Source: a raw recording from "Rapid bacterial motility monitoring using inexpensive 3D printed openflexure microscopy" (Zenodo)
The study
A miniature soft-agar motility assay for antibiotic susceptibility. Cultures of Pseudomonas aeruginosa or Escherichia coli (about 1e8 CFU/mL) were added to the open end of 200 µm plastic microcapillaries filled with 0.4% Mueller-Hinton agar containing gentamicin, ceftazidime or no antibiotic. One inlet per condition was filmed.

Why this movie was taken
It is the P. aeruginosa ATCC 10145, ceftazidime 4 µg/mL condition; other P. aeruginosa files include no drug, ceftazidime 0.5 and gentamicin 4 µg/mL. Cells are unstained; LED bright field, OpenFlexure microscope. Top: bright field in grey. Bottom: same field minus its median over time, band-pass filtered and amplified; moving cells would be small dark or bright dots, stationary objects vanish, and wall outlines or field-wide grain changes come from drift or compression. The capillary runs diagonally, its inlet probably at the dark band at upper right (inferred). About 0.6-0.7 µm/pixel (inferred). 120 frames, each the mean of two camera frames, about 0.133 s apart (timing approximate), 41.7-57.7 s into the file. Time since adding bacteria and temperature are unknown; no stimulus is recorded during the excerpt. The focal plane is thinner than the capillary.

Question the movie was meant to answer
Are bacteria moving at the inlet and inside the capillary at this ceftazidime concentration, and if so where and how much?

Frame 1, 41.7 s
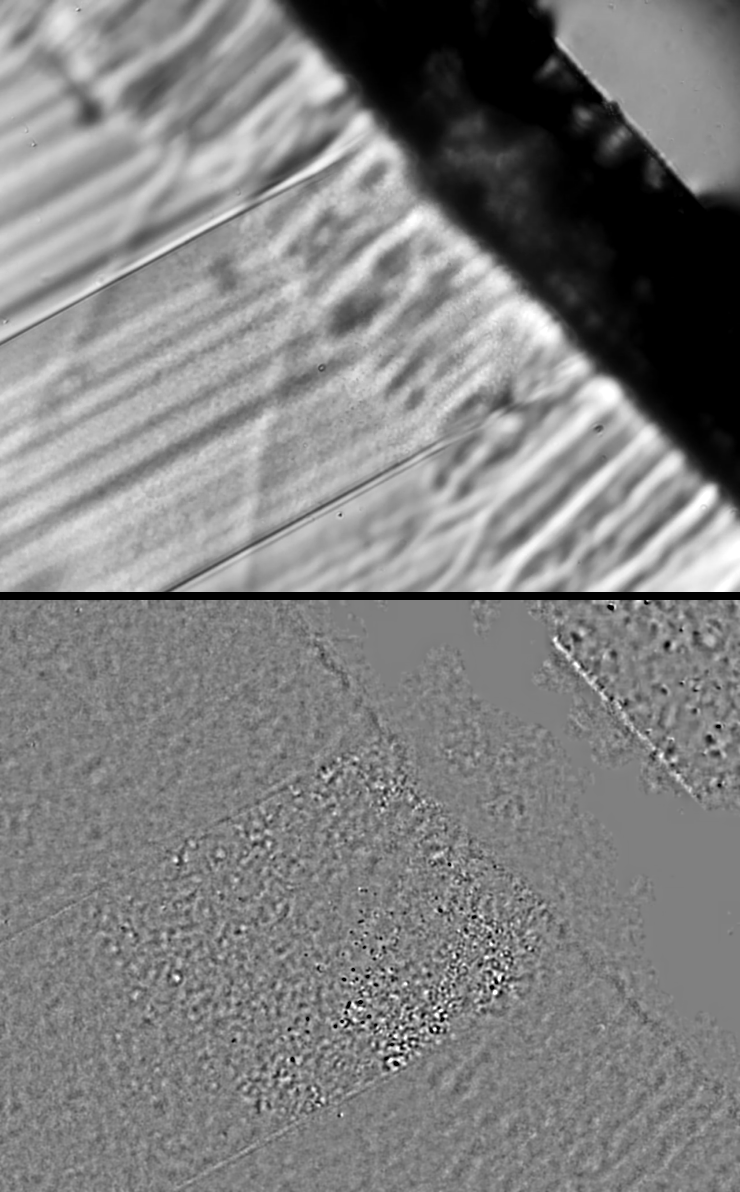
The system is a population of Pseudomonas aeruginosa meeting a soft-agar-filled capillary at its open end. Each rod normally swims by rotating a single polar flagellum powered by ion flow across its membrane, and it spreads through 0.4% agar by threading the water-filled pores, reversing when trapped and, where nutrient gradients form, biasing its runs by chemotaxis. Ceftazidime does not attack this motor. It inhibits penicillin-binding proteins, chiefly PBP3, which builds the division septum, so susceptible cells typically elongate into filaments before lysing, and swimming can persist until the envelope fails. The movie therefore asks whether cells at 4 µg/mL still move and how far in they reach.

Bacteria have probably already entered the agar: dots displaced from the time-median background fill the lumen to roughly one capillary width from the inlet, then thin out deeper, and they stop at the walls. They are densest near one wall close to the inlet, perhaps through local crowding, though cells there may simply lie nearer the focal plane. Similar dots occupy the fluid beyond the dark band, probably the inoculum. The dots look compact, with no obvious long filaments. One frame cannot separate swimming from Brownian jiggling or flow.

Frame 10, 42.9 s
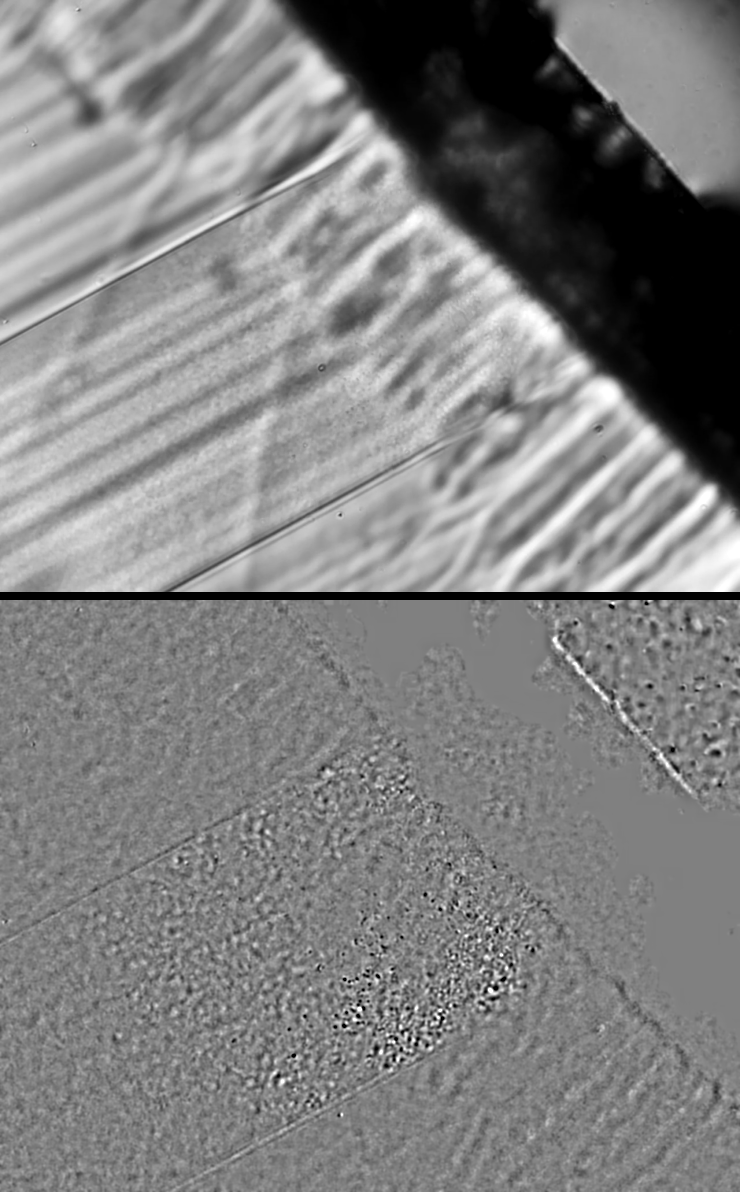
The population inside the agar stays active but does not visibly advance over this 1.2 s. The fine dot pattern changes between frames, while the crowded zone by one wall and the sparser reach deeper in keep their outlines. That is unsurprising: in soft agar, pore trapping and reversals turn individual swimming into a much slower spread of the population.

Many cells in the crowded zone hold nearly the same place, most of them shifting only about a micrometre, as jiggling without swimming would give, whereas some neighbours fade or appear. Free *P. aeruginosa* swim at about 30 µm/s (PMC13188907), enough to scramble their positions here, so most of these cells are not running. Slight drift also leaves residuals at fixed specks, so the moving fraction stays uncertain.

In the outside fluid, one conspicuous cell or clump travels steadily for nearly 10 µm, roughly parallel to the dark band's edge, at about 8 µm/s. That is too far for diffusion. Two conspicuous neighbours barely move, so it is either swimming slowly or riding a local current, or those two are stuck.

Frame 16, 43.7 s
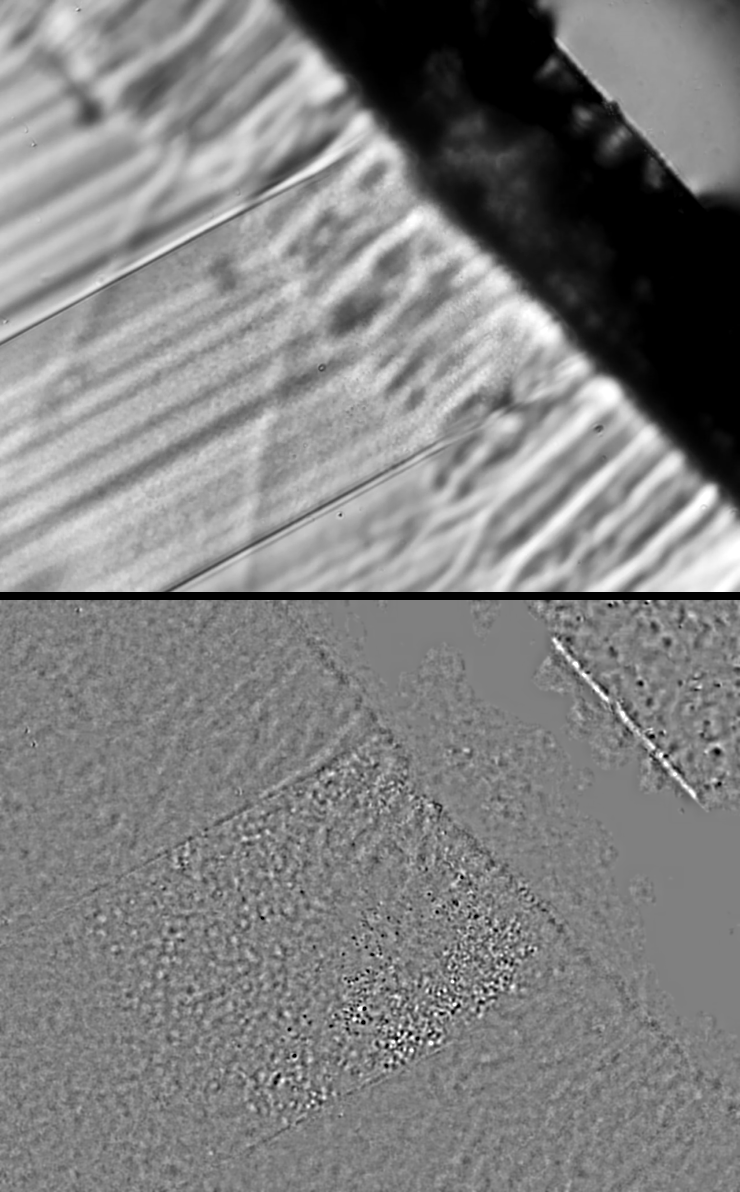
The population again makes no net advance, and much of its activity now looks local and slow. Near the wall, small groups of cells, especially at the deeper edge of the crowded zone, keep roughly the same arrangement through 0.8 s while individual dots flicker or shift by about a micrometre. A cell swimming freely at tens of micrometres per second would cross many body lengths in that time, so these cells are probably drifting by diffusion, which would move a free rod about this far, or are held in pores or tethered. They could also be motile but temporarily trapped, since a turning flagellum gives little progress in a dead-end pore.

The outside fluid differs. A faint, defocused cell there probably makes a steady run of about 10 µm beside the dark band, at roughly 20 µm/s, before it fades near 43.4 s. The larger cell or clump keeps travelling the opposite way along the band at about 8 µm/s. Opposed movements fit individual swimming better than one shared flow. The dots remain compact, so ceftazidime-induced filamentation is still not evident at this resolution.

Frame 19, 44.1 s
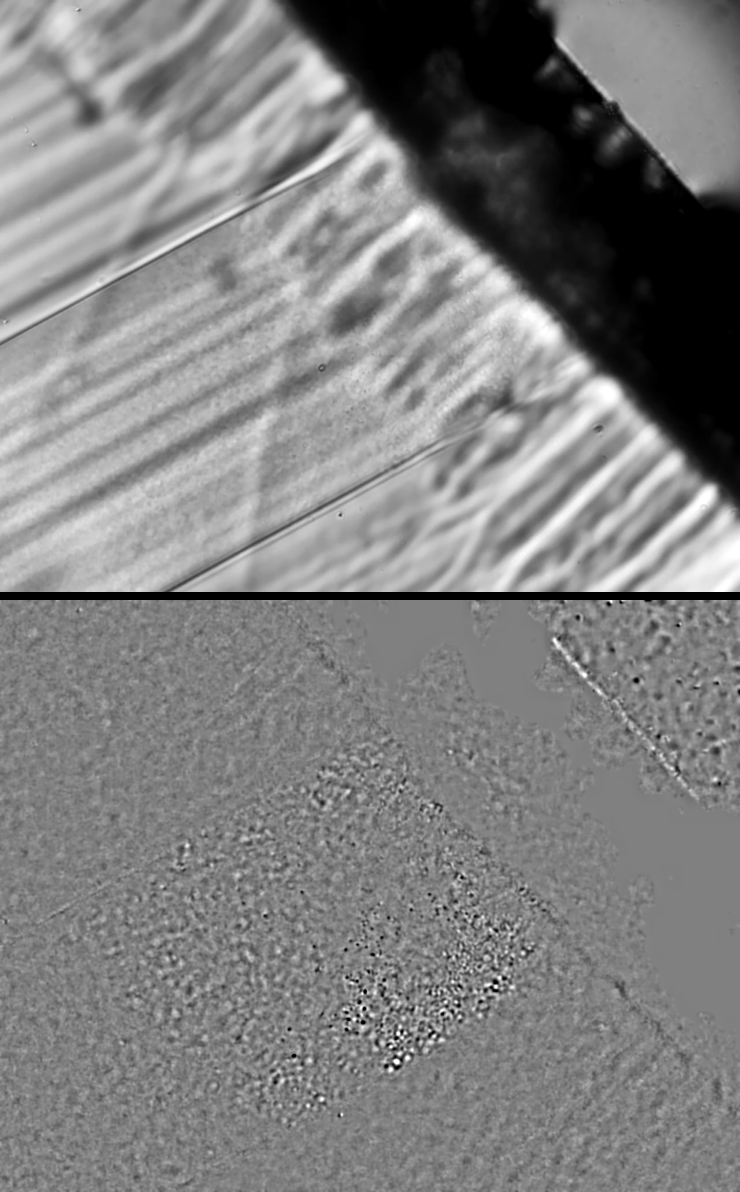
The cells near the wall are mostly creeping rather than running: over these 0.4 s many dark dots at the deeper edge of the crowded zone stay in recognisable groups, shifting by about half a micrometre or flickering. Free-swimming *P. aeruginosa* would typically cover several body lengths in this time. Brownian motion, or motile cells briefly stalled in agar pores, explains the slow movement better, though fast cells could blur out or leave the thin focal plane unnoticed.

These dots stand out against the time median. Cells fixed throughout the clip would largely cancel out, which suggests that those seen here wander, wobble or change focus over longer times rather than being permanently locked in place.

In the outside fluid, the conspicuous cell or clump continues along its line for about 3 µm, at about 8 µm/s, well beyond diffusion. The other dots there rearrange without a shared direction. The population makes no net advance.

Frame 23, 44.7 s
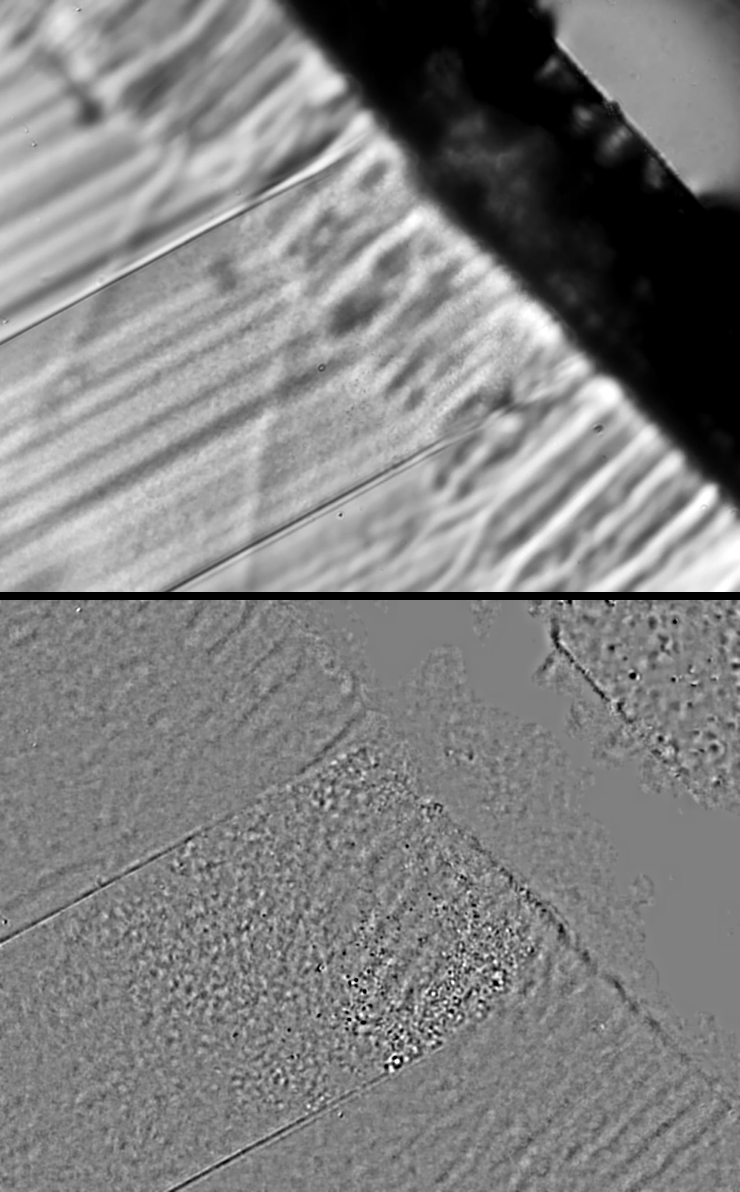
The cells inside the agar keep creeping, with no net advance over these 0.5 s. Small groups at the deeper edge of the crowded zone stay recognisable from frame to frame, with most individual cells shifting less than a body length. A swimmer at tens of micrometres per second would jump several micrometres between successive frames, whereas diffusion alone would move a rod less than about a micrometre over the whole interval. The visible cells therefore fit Brownian wandering or stalling in pores better than running, though fast, faint swimmers could still be missed.

In the outside fluid, a few conspicuous cells also stay near their places, so agar confinement may not be the only reason for slow movement. The larger cell or clump among them keeps travelling, by about 4 µm, so movement there varies from cell to cell.

The last step coincides with a small whole-field shift, so the fainter dots deeper in the lumen are not evidence of cells leaving. Ceftazidime typically acts over tens of minutes to hours, so no drug response is expected on this timescale.

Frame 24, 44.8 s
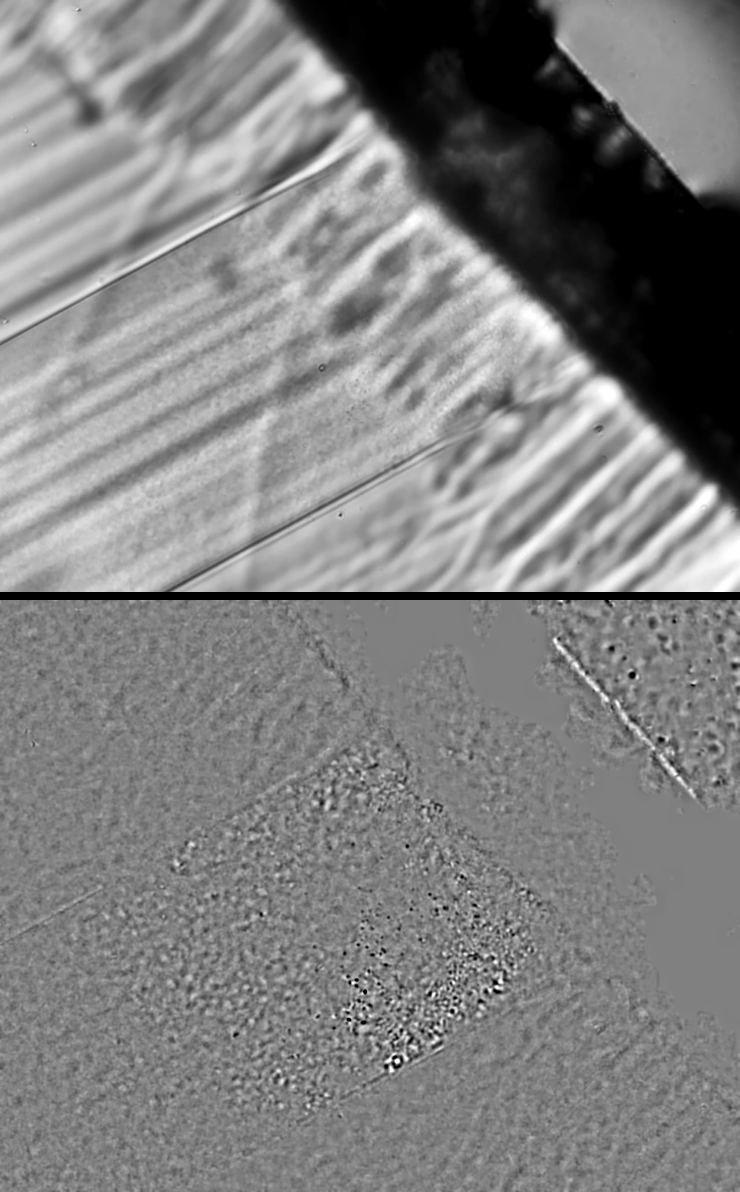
The cells that can be matched stay almost in place over this single 0.13 s step, and the population does not advance. The groups at the deeper edge of the crowded zone keep their spacing, and an isolated cell nearer the middle of the lumen barely shifts. Diffusion should move a rod only a few tenths of a micrometre in this time, whereas a typical swimming *P. aeruginosa* would cover several micrometres, so these cells are not running now. They may be immotile, or stalled between runs.

In the outside fluid, at least two conspicuous cells also hold position. With no agar there to trap them, this adds to the case that some cells are simply not swimming, although they could be stuck to a surface or could be larger clumps.

Many cells against the wall change contrast, but the capillary edges change too, so a small shift or refocus probably contributes. The dots newly clear along the opposite wall are not evidence of arrivals.

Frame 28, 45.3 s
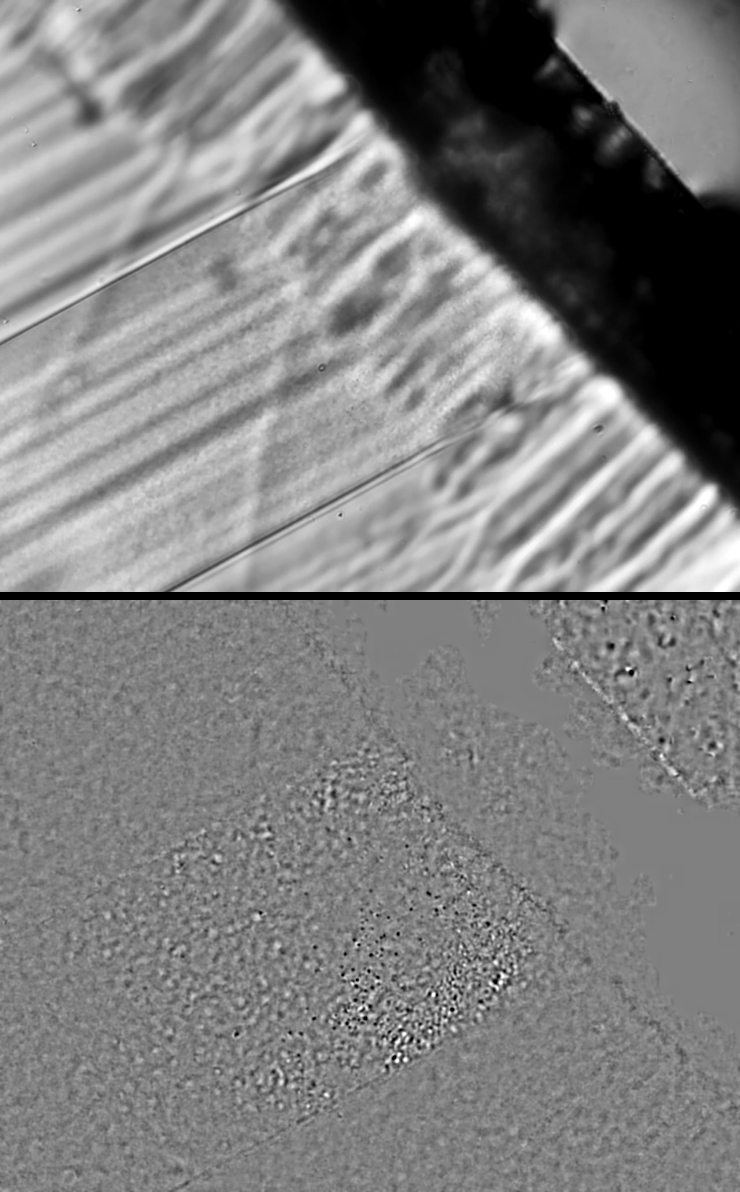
The cells near the wall stay put for another half second, and no run appears. The loose group at the deeper edge of the crowded zone keeps its arrangement in every frame, and a few separate cells nearer the inlet edge move less than about a body length. Diffusion would carry a free rod roughly half a micrometre in this time, whereas a swimmer would travel many body lengths, so these visible cells are not making swimming progress. Continuous tracking makes stalling between short runs less likely for them, though longer pore trapping remains possible.

At least two conspicuous cells or clumps in the outside fluid also hold position, giving no sign of bulk flow there. If such cells are truly immotile, low motor energy from oxygen depletion in a dense inoculum is one guess; ceftazidime has no direct action on the motor. The dots along the opposite wall fade as the whole-field edge contrast changes, supporting the earlier view that they were not arrivals.

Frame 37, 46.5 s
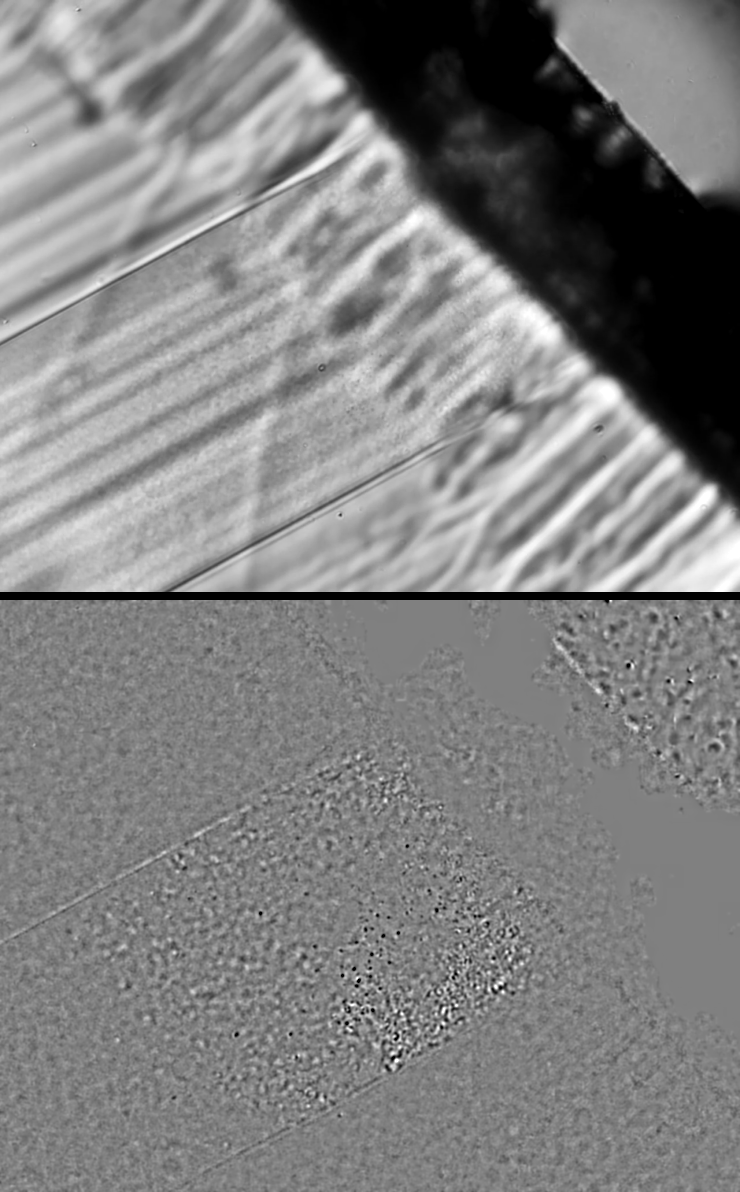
Most cells by the wall stay near their places for another 1.2 s, but one swims. At the deeper fringe of the crowded zone, a cell that had been still sets off at about 45.8 s and covers roughly 8-14 µm in the next half second or so, at nearly 20 µm/s, before fading. Its flagellum is evidently working, and a still cell here is therefore not necessarily an immotile one. In soft agar elsewhere, *P. aeruginosa* alternates runs with pauses in which the confined body reorients (PMC13188907).

The loose group nearby remains recognisable throughout, its members shifting by about a micrometre, so Brownian wandering or long pauses are enough for them. The population does not advance.

In the outside fluid, a small cell passes close to a larger ring-like body at roughly 11 µm/s, and the travelling cell or clump covers another 5 µm. Others hold position, and one increasingly resembles a defocused ring without travelling sideways, so it may be drifting slowly through the focal plane. The compact cells give no sign of filamentation.

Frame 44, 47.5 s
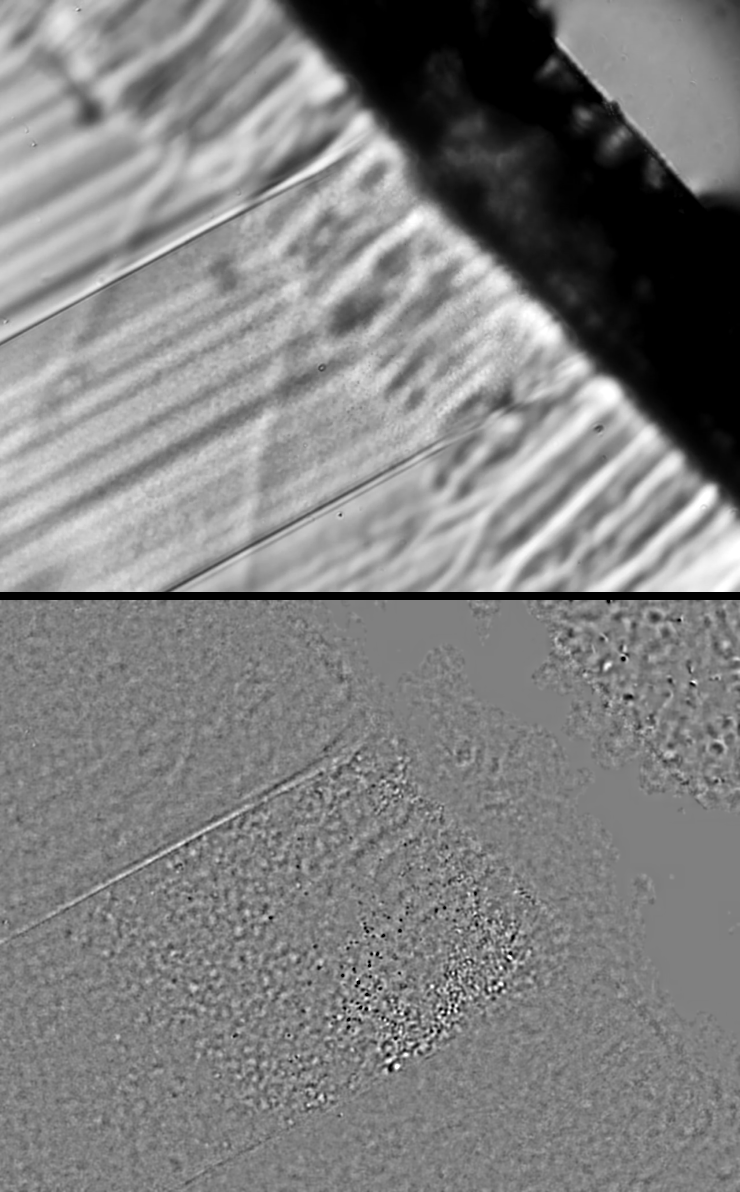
Most cells near the wall still make no swimming progress over this second, but deeper in the lumen an isolated cell that had been holding its place probably darts off at about 47.1 s. It moves some 7 µm in the last 0.4 s, about 16 µm/s, dimming briefly on the way, perhaps as it tilts or changes depth. Diffusion would carry a free rod less than a micrometre in that time, so flagellar thrust is the better explanation. The loose group at the deeper edge of the crowded zone keeps its arrangement, and the population does not advance.

In the outside fluid, the conspicuous cell or clump travels another 5 µm, still far slower than a typical swimmer. A bright spot emerges close beside it, probably another cell at a different depth. Slow swimming or a local current could drive the travel. The wall outlines strengthen midway, so small focus changes contribute to the flicker, but not to these displacements.

